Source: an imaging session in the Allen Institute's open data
# Seen but scored as missed: a column of visual cortex in a mouse that stops to answer

By the rules of its task, this mouse did poorly. It was meant to lick whenever a flashing picture changed, and it licked in time for only 116 of 264 changes. Its primary visual cortex (V1) and its legs both did much better. V1 marked the missed changes as clearly as the reported ones, and on most misses the mouse began braking hard about 150 ms after the new picture appeared. It was a fast runner that stopped before licking, and it often ran out of time or gave up on the lick.

The recording also exposed sharp differences within the cortex. Cells about 208 µm deep answered pictures first, and many of them favoured slow walking. Just 40 µm lower, cells answered 30 ms later and more often favoured fast running. The whole column quietened when the mouse braked for a change, and stayed quiet for longer if it drank.

## The circuit and the experiment

Signals from the eye reach V1 through the thalamus, which feeds layer 4 most strongly. Layer 4 drives layers 2 and 3 above it, which pass signals to other cortical areas and down to layer 5. Locomotion and arousal adjust how strongly these cells respond.

The animal was a six-month-old female in the Allen Institute's change-detection training, at the stage where natural photographs replace gratings. For an hour, one of eight images flashed for 250 ms every 750 ms, with grey in between. After an unpredictable number of repeats the image changed, and a lick 150 to 750 ms later earned water. The mouse was head-fixed on a wheel and chose to run for 90% of the task, at a median of 41 cm/s.

Its neurons, excitatory and inhibitory alike, were targeted with the fast calcium indicator jGCaMP8s, tethered to ribosomes to keep it in the cell body. A two-photon microscope followed 3,587 cells in eight stacked planes, each 400 µm wide, at nominal depths of 50 to 324 µm. Below, "upper cells" are those at 50 to 129 µm. Activity is given as a percentage of each cell's baseline fluorescence. Light from the screen leaked faintly into the microscope and has been subtracted from the fluorescence. All measurements come from this one session, and findings from other work are marked as such.

## The mouse brakes for changes it fails to report

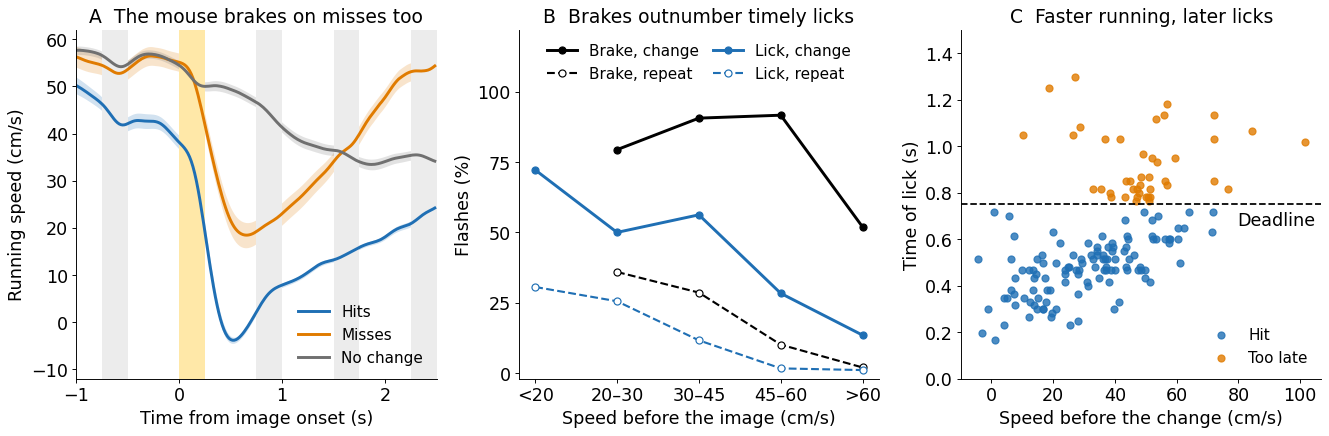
The mouse seldom began licking at speed: 88% of its lick bouts started with the wheel below 10 cm/s. Braking was therefore the first visible part of its answer. Count a brake as losing at least half of a running speed above 20 cm/s within about half a second. The mouse then braked for 80% of the changes it met while running, against 18% of repeats met at the same speed. It braked on 90 of 133 running misses, or 68%, against 13% of comparable repeats (panel A; yellow marks the changed image, or the matching repeat).

The speed at which a change caught the mouse strongly predicted the score. It earned water on 64% of changes below 30 cm/s and on 13% above 60 cm/s. Some of the slow successes were probably guesses, since it also licked at 28% of repeats below 30 cm/s, against 1% above 60 cm/s. Between 45 and 60 cm/s it braked for 92% of changes but licked in time for only 28% (panel B). Successful licks came at a median of 420 ms from below 30 cm/s and 600 ms from above 45 cm/s (panel C). On 42 misses the lick did arrive, typically 100 ms after the deadline.

The simplest explanation is mechanical: a faster mouse takes longer to stop. Motivation probably contributes too, since 48 of the 90 braked misses led to no lick and the mouse largely gave up licking in two stretches of the hour. Outside those stretches, success still fell from 71% below 30 cm/s to 35% above 45 cm/s. In this animal, the lick count badly understates what was detected at speed.

## V1 signals a change whether or not the mouse acts

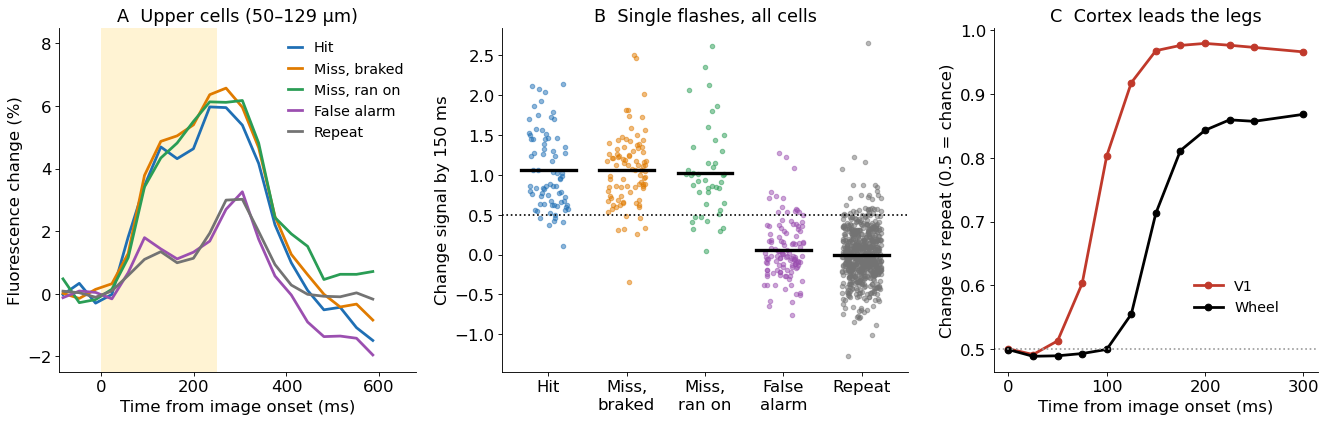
A changed image drove V1 much harder than the same image repeated, and the early response looked alike whatever the mouse did next (panel A). The pattern across all cells can be summed up as a change signal, scaled so that an average repeat is 0 and an average change is 1, and judged on trials that played no part in defining it. By 150 ms it stood at 1.06 on running hits, 1.06 on misses with braking and 1.03 on misses where the mouse ran straight on (panel B). Each value is uncertain by less than 0.1. The signal exceeded a level reached by only 5% of repeats on 88% of all hits and 86% of all misses.

V1 also led the legs (panel C). On a scale where 0.5 is chance and 1 is perfect, the cells separated changes from repeats at 0.80 by 100 ms and 0.97 by 150 ms. The wheel was still at chance at 100 ms and reached 0.81 only at 175 ms. The cortex thus had a lead of about 75 ms, so its early signal cannot be a result of slowing down. The typical successful lick followed much later, at 480 ms.

Two observations qualify this. First, the images were not equal. The two with the weakest change signals, 0.60 and 0.84, drew brakes on only 42% and 61% of changes, against 76 to 93% for the rest. They account for 24 of the 43 changes the mouse ran through. Across just eight images the relation is only suggestive, but some misses may be truly perceptual.

Second, V1 activity before the change partly predicted braking, with a correlation of about 0.3 beyond image and current speed. This shrank to about 0.1 once recent running, reward history and the previous image were allowed for, so it probably reflects engagement. Most failures seem to arise downstream of these cells, where evidence is turned into action. The recording cannot show that V1 itself triggers the brake.

## False alarms, like hits, follow a slow wind-down

The mouse licked at about 12% of the repeats on which a change could have come. V1 had seldom signalled a phantom change. On running false alarms its change signal averaged 0.06, close to that of ordinary repeats. There was a small excess: 12% of false alarms crossed the threshold above, against 3% of matched repeats without a lick. Sensory noise may therefore explain a few.

The body gave much earlier warning. Average speed fell from 50 cm/s two seconds before a false lick to 35 cm/s one second before, and 25 cm/s at half a second. The slowing was under way well before the flash that the mouse appeared to answer. Hits were preceded by nearly the same decline, from 49 to 36 to 30 cm/s, so it marks a mouse ready to lick, rightly or wrongly.

V1 followed the slowing, as the slow-preferring cells described below doubled their signal and the fast-preferring cells halved theirs. At matched running speeds, activity before the flash foretold a false lick only weakly (about 0.65, where 0.5 is chance). A reasonable guess is that an urge to try the spout builds elsewhere in the brain, and that V1 mainly registers the slowing it causes.

## A thin sheet of cells answers first

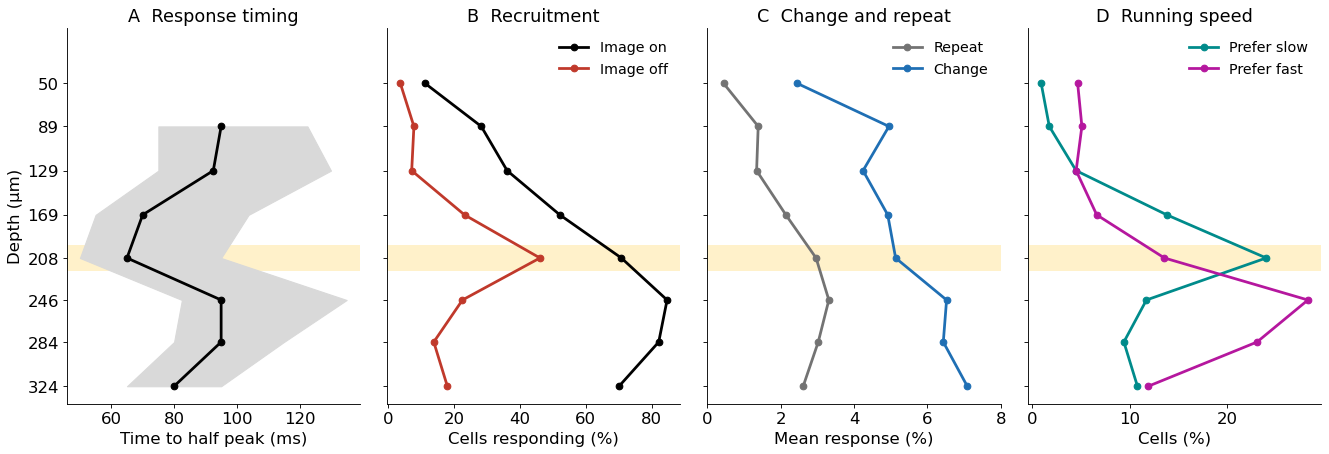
The flash did not reach all depths together (panel A; the grey band spans the middle half of strongly responding cells). Cells at 208 µm reached half their peak response at a median of 65 ms, and those at 169 µm at 70 ms. Cells at 89 and 129 µm took about 95 ms. So did cells at 246 and 284 µm, immediately beneath the fastest sheet. The deepest cells, at 324 µm, were earlier again, at 80 ms.

Individual cells kept their place in this order across separate halves of the trials (correlation 0.86). The order is no accident of scanning, because the leaked screen light registered in all eight planes within 2 ms of the same moment.

The early sheet also reacted most to a picture's disappearance, which, judging by the leaked light, was also a step up in brightness. At 208 µm, 46% of cells gave a fresh rise when at least one of the images went off, against 7% of upper cells and 14 to 23% in the planes below (panel B). The widest recruitment lay deeper. At 246 to 284 µm, 84% of cells responded to at least one repeated image, against 30% of upper cells. Upper cells were also choosier: 62% of their responders answered just one image, against 23% at 246 to 284 µm. Other work has likewise found responsiveness nearly doubling from layer 2 to layer 4 (O'Herron et al., 2020), though part of any such gradient may reflect how easily each cell's activity is detected.

Quick responses to both onset and offset are what direct thalamic input should produce. The 208 µm sheet is therefore probably in layer 4 or at its upper border. The second early group, whose cell bodies are larger (about 13 µm across, against 10), could be layer 5 cells with their own thalamic input. These assignments are guesses. The depths are shallow for those layers, so the cortex may have been compressed or the surface misjudged. Whatever the labels, the fastest cells and the most widely recruited cells occupy different depths.

## One repeat is enough to weaken the response

A change evoked a larger response than a repeat of the same image, at the same running speed, in 37% of cells. Only 1% showed the reverse. The contrast was smallest in the early sheet, where changes gave 1.7 times the repeat response. It was 2.0 at 246 to 284 µm, 2.7 at 324 µm and 3.4 in upper cells (panel C above).

The upper cells stand out because they respond so little to repeats. The absolute extra response, about 2 to 4.5 percentage points, varied much less with depth. Estimated spiking, with ongoing activity included, gave smaller ratios with the same tendency: 2.1 in upper cells and 1.2 at 246 to 284 µm.

The extra response lasted a single flash. On 33 changes that the mouse ran through without licking, upper cells gave 1.4% to the last flash of the old image, 4.6% to the first flash of the new one and 1.5% to its second flash. Neither stopping nor reward can explain that fall.

The likely mechanism is adaptation that accumulates along the pathway. Synapses used by one image would still be weakened when it returns, whereas a new image would find fresh ones. A model built on such synaptic depression reproduces neural and behavioural features of this task (Hu et al., 2021). Electrode recordings have distinguished early adaptation in layer 4 from a surprise response in the upper layers at 150 to 230 ms (Gallimore et al., 2023, preprint). The signal here is present by 100 ms, which favours adaptation, although this task cannot cleanly separate the two.

## Stopping turns the column down, and drinking keeps it down

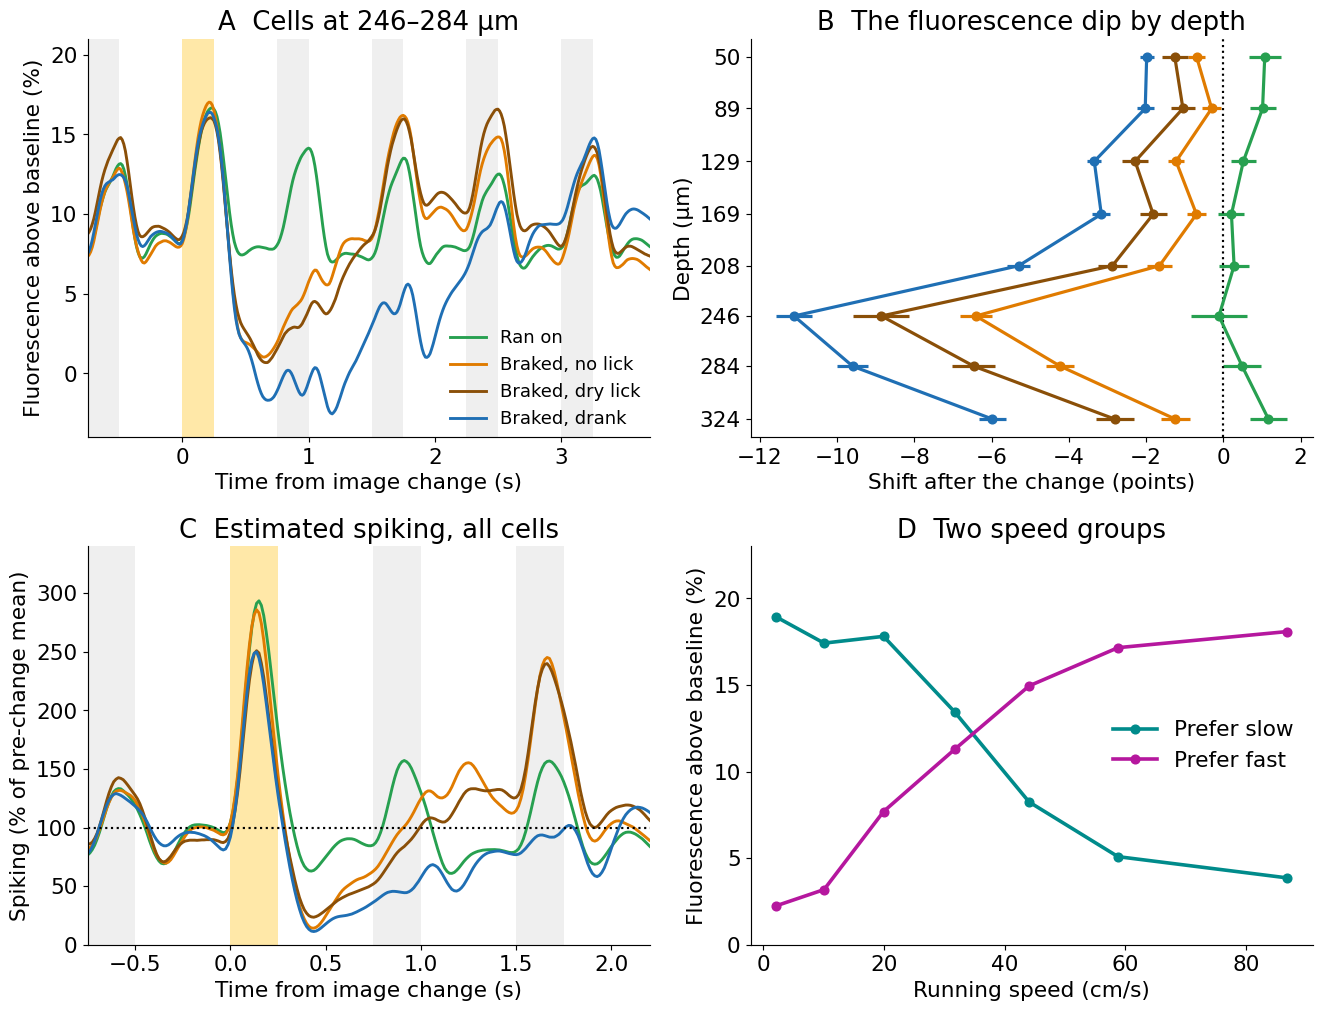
Within a second of a successful detection, most of the column became quieter. Activity fell reliably in 56% of cells and rose in 10%, and estimated spiking dropped by more than half. The dip was deepest at 246 to 284 µm, where 74% of cells fell and mean fluorescence lost 10.3 percentage points. Upper cells lost 2.4 points (panels A and B). The deeper cells mainly had more activity to lose: their estimated spiking fell by 63%, against about half in upper cells and in the early sheet.

The many kinds of miss help to separate the causes. When the mouse ran through a change, the cells at 246 to 284 µm did not dip at all. When it braked without licking they lost 5.3 points, and when it braked and licked a dry spout they lost 8.0. Speed was similarly low, 4 to 6 cm/s, in these two cases and on hits. The cells recovered about 1.4 s after the change on unrewarded stops, but took 2.7 s when the mouse drank. Spontaneous brakes during repeats gave a smaller dip of 3.5 points, so no image change was needed.

Most of the initial fall needed neither licking nor water (panel C). Between 0.35 and 0.75 s after the change, estimated spiking across the column fell by about 60% when the mouse only braked and by 75% on hits, against 13% when it ran on. The outcomes then diverged. Just after one second, as the mouse set off again without having licked, spiking overshot its usual level for that point in the flash cycle by about half. In the drinking mouse it was still 40% down. Running is known to strengthen V1 responses, and withdrawal of that drive probably starts the dip. Sustained licking, water or the slower return to running may then prolong it.

Visual responses shrank as well. Strongly driven cells answered their best image with 28% during running, 16% during unrewarded stops and 12% while the mouse paused to drink. Yet the population still identified the image on 142 of 143 flashes shown during drinking. V1 lost response strength while keeping the identity of the picture.

A shift of focus is unlikely to be the main cause. At 246 to 284 µm, the cells' large transients shrank far more than their lowest fluorescence levels did, and four-fifths of the dip survived full subtraction of the surrounding glow. Even the quietest cells at that depth dimmed, however, so some optical contribution remains possible. Blinks and pupil changes were not measured.

## Slow and fast running favour different depths

Away from licking, running did not simply raise every cell's activity. About 11% of cells were clearly more active at 5 to 25 cm/s than above 50 cm/s, and 13% showed the reverse. Fewer than 1% did either when activity and running were shifted out of register. On separate trials, strongly slow-preferring cells fell from 18% at a walk to 4% at a sprint, while fast-preferring cells climbed from about 5% to 18% (panel D above).

The two groups were intermingled but peaked in neighbouring planes (panel D of the depth figure). Slow-preferring cells made up 24% of the early sheet at 208 µm. Fast-preferring cells made up 28% at 246 µm. Among upper cells the two groups amounted to only 3% and 5%.

The preferences did not need pictures. On the plain grey screen before and after the task, 88% of slow-preferring and 76% of fast-preferring cells kept their direction of preference, although that comparison rests on only about 25 seconds of slow walking.

Rising, falling and peaked speed tuning are all known in mouse visual cortex (Christensen and Pillow, 2022). The notable feature here is that the balance reverses over 40 µm. Because the slow group is concentrated in the early sheet, it may inherit its preference from the thalamus, although its cells answered no sooner than their neighbours there. That input need not be a motor signal: a changing pupil, eye movements or the sight of the wheel could supply it. Slow walking also occurred mostly around stops and restarts, so these cells may partly signal the transitions.

## Suppressed cells fill the gaps between pictures

At least one image lowered the signal of 19% of cells, and 8% were suppressed without being excited by any image. A small group of 47 cells, scattered through all depths, was suppressed by at least five of the eight images and excited by none. Their signal fell from 26% to about 8% during each flash and climbed back by 600 ms after its onset, shortly before the next one. On a continuously grey screen they sat at 11 to 14%, so the rhythm involves extra activity in the gaps as well as loss during the pictures.

These cells resemble VIP interneurons, an inhibitory class that in this task is suppressed by familiar images and ramps up between them (Garrett et al., 2020). Their type is unknown here, and they did not behave like a general clock for the next flash. In 43 of the 47, activity late in the gap depended reproducibly on which image was being repeated. The median cell reached 47% after its best image and 3% after its worst.

A rebound from image-specific inhibition, or a response to local brightening or an afterimage when the picture vanishes, would explain this. In each case, these cells carry a trace of the last picture across the half second of grey that the mouse must bridge. Whether the animal uses that trace, or relies on adaptation alone, remains open.

